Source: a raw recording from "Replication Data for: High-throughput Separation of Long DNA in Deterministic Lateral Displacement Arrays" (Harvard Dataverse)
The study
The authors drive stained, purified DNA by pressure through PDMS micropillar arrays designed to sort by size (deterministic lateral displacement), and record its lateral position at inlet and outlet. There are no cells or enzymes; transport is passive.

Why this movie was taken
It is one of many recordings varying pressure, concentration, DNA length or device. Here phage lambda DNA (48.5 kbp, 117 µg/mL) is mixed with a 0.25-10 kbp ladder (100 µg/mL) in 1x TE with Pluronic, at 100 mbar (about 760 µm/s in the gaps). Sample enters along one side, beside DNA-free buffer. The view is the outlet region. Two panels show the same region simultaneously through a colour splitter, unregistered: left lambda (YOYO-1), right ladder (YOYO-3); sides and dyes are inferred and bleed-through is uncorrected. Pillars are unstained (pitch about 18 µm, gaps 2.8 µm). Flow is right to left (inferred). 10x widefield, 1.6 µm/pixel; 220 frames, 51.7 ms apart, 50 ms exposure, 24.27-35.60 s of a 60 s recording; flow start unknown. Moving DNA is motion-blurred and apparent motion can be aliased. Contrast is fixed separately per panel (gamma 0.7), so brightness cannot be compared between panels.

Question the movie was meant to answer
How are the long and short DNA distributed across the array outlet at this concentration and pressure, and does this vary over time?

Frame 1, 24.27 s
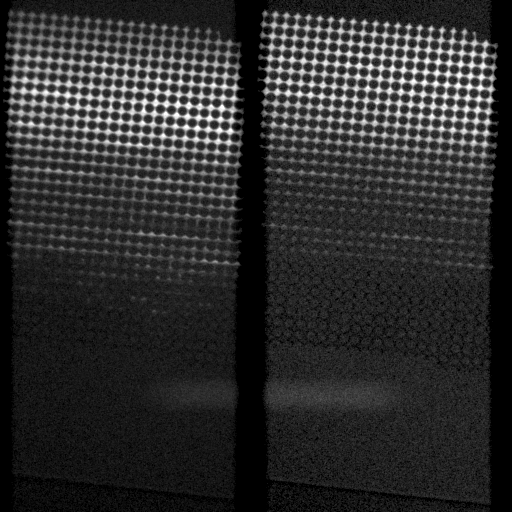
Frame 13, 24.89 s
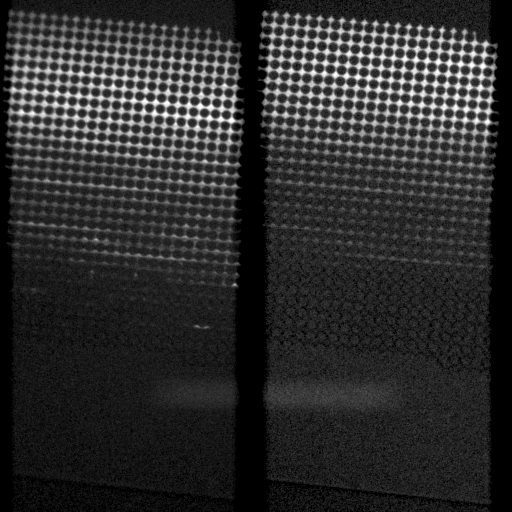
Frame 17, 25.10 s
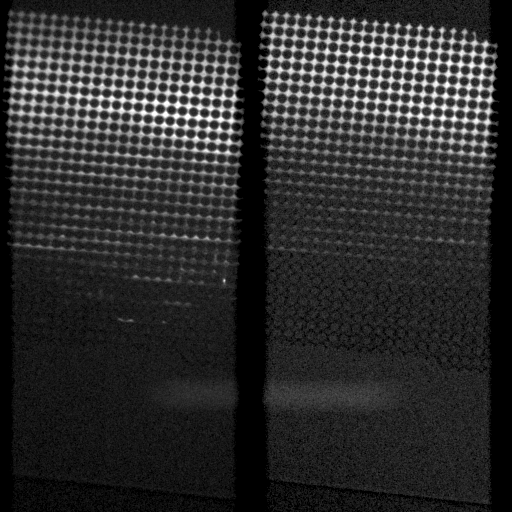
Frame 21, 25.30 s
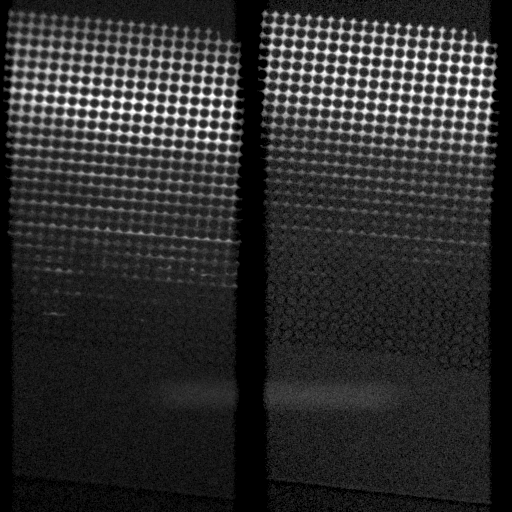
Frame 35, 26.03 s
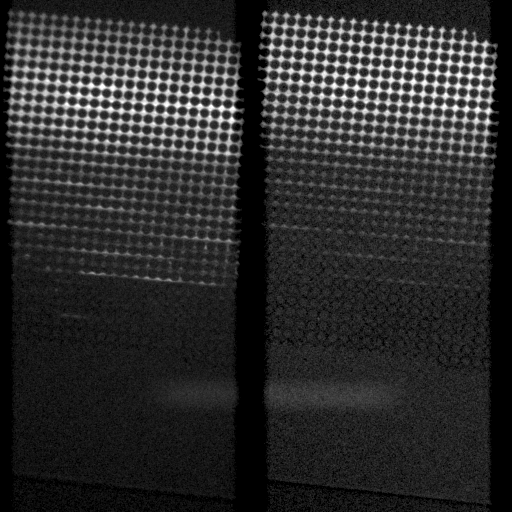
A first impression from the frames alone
Dense core moves at about half the speed of the fringe. The notes put concentration fronts at about 500 µm/s in the dense rows, 600-800 µm/s at the flank and 850-1000 µm/s in fringe trains, at one applied pressure. Local thickening by overlapping lambda coils is a likely cause, because it would slow the core and divert flow toward the buffer side. If so, the sample alters the velocity field that sorts it. This is inference: the fronts were measured by eye, and position in the gap, channel depth or pillar drag could also contribute.

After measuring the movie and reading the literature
Crowded DNA lanes move slower than thinner ones
In the one trackable movie of concentrated viral DNA in a pillar array, DNA patterns in five crowded lanes drift at about 60% of the speed of patterns in thinner lanes a few rows away, but it is not settled whether the crowded liquid is thicker or the thin DNA threads simply ride in the fastest part of each gap.

Some tests the claim needs could not be run: there are no tracer beads, no depth information and no second trackable concentrated movie. A within-row test of speed against brightness was null. The claim therefore rests on one movie.

Concentrated lambda DNA leaves this sorting array as a dense band slightly off the sample-side wall, with a dimmer flank, intermittent bright threads and isolated molecules beyond. The first reader judged by eye that the core moves at about half the speed of the fringe. Measured over all 220 frames, this is largely right. Five core rows move at 526-609 µm/s, and 11 of 11 rows in the flank and threads are faster. The group ratio is 0.62, range 0.59-0.66. The method recovers synthetic speeds and finds nothing in shuffled frames. But speed does not keep rising outward: the outermost sparse molecules are slower again, at 476-661.

Two dilute movies show that lane position alone does not produce this. For identical row sets their ratios are 1.07 and 1.22, and their fastest molecules move equally in both sets (1.01 in each). They are not uniform, however: displaced lambda is two to three times slower than free lambda in some lanes, with no crowding. In the concentrated movie, speed falls with lambda signal (Spearman -0.79), and rows 3 and 11, at similar lambda on opposite flanks, move alike. Yet among rows 17-23 the brighter rows are the faster ones.

The mechanism is untested. Local thickening of a semidilute solution (C/C* about 2.6) fits the modest size. But widefield imaging averages over depth, and a filled lane reports a mixture of slow and fast laminae while a thread may report the centre. Simulated filling lowers a 950 µm/s centreline to 620-704, most of the gap. Core patterns also decorrelate faster. Against filling alone, the core's fast edge is 0.72 of the flank's, where simulated filling gave about 0.88, though with large scatter. The core also matches free dilute lambda at the same listed pressure, so the threads may be fast rather than the core slow; the sessions are not cross-calibrated. The ladder panel mostly mirrors lambda. Diversion of flow to the buffer side is untested.

I put viscosity as the main cause at about 0.48 and position in the gap at about 0.38. The source paper gives only mean flow and lateral distributions. The nearest paper opened, from the same group, already says that dense DNA waves alter flow by higher local viscosity. What is left is a measured lane-by-lane case. Neutral beads in concentrated and buffer-only runs, resolved in depth, would settle it.

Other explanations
1. Position within the gap or depth (main cause, about 0.38): the core fills each lane and reports a profile-averaged speed, while threads ride mid-gap. For: a synthetic lane with 950 µm/s centreline reads 768-828 if filled in one cross-direction and 620-704 if filled in both, near the core's 578; simulated medians 595 against 868, ratio 0.69, against the measured 0.57; core patterns decorrelate faster (0.39-0.46 at 12 pitches against about 0.7); core fluctuations are broader across the lane. Against: the fast edge is lower in the core than filling predicts (noisy); at the resolved lane centre the core is still 531-600 against 920-1010 in rows 14-21.
2. Displacement mode or pillar contact (main cause about 0.07, contributor likely): displaced lambda is slow without crowding, 186-267 µm/s in dilute rows 18-21 at 100 mbar, and 373-386 in bright rows 12 and 15. It explains rows 24-27 here.
3. Wall, device or lane geometry (about 0.03): the same lanes in both dilute movies do not show the contrast; the odd/even alternation is unexplained and may be geometric. 
4. Elastic instability (about 0.03): no wave test was made. 
5. Aliasing, blur, excerpting or bleed-through (about 0.01): tracks are continuous, synthetic speeds are recovered, halves mostly agree; excerpting could only matter if these 11 s are unusual. Depth projection, however, is what rival 1 rests on.

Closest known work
Nearest: PMC10603618 (opened, passages): lambda DNA in pillar arrays; says waves influence the flow by their higher local viscosity and that flow trajectory measurements are still needed. Left as new: a measured lane-by-lane speed contrast with dilute controls, below 1 mm/s, in a sorting array, in one movie.
PMC9611613 (opened): same data and device; concentration effects on position, not on speed by lane.
PMC10893274 (opened, passages): DNA waves in pillar arrays; mean velocity from Q/A; no lane-speed profile in those passages.
PMC5827740 (opened, passages): non-Newtonian carrier changes DLD critical size through a flatter gap profile; carrier uniform, not the sample itself.
PMC5517621 (opened, passages): viscous core beside water sheath; width depends on velocity and viscosity ratio; no DNA or pillars.
PMC12943604 (opened, passages): co-flow viscometer by channel occupancy; same principle, different system.
PMC7366636 (not opened, abstract opening only): local viscosity of non-Newtonian fluid in a porous structure from velocimetry.

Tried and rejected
Hand-picked dilute rows as a 'flat' control: replaced by identical row sets and fast-edge speeds, because well-correlated dilute rows vary about 2-3 fold. Within-row speed against brightness: null and weak. Ladder panel as an independent tracer: rejected as likely bleed-through. Absolute speeds between movies: not trusted. Deconvolved speed distributions: noisy singly, used only as group averages. Gap-profile synthetics leave the position rival open. The 500 and 2000 mbar movies were opened but are too fast to track.

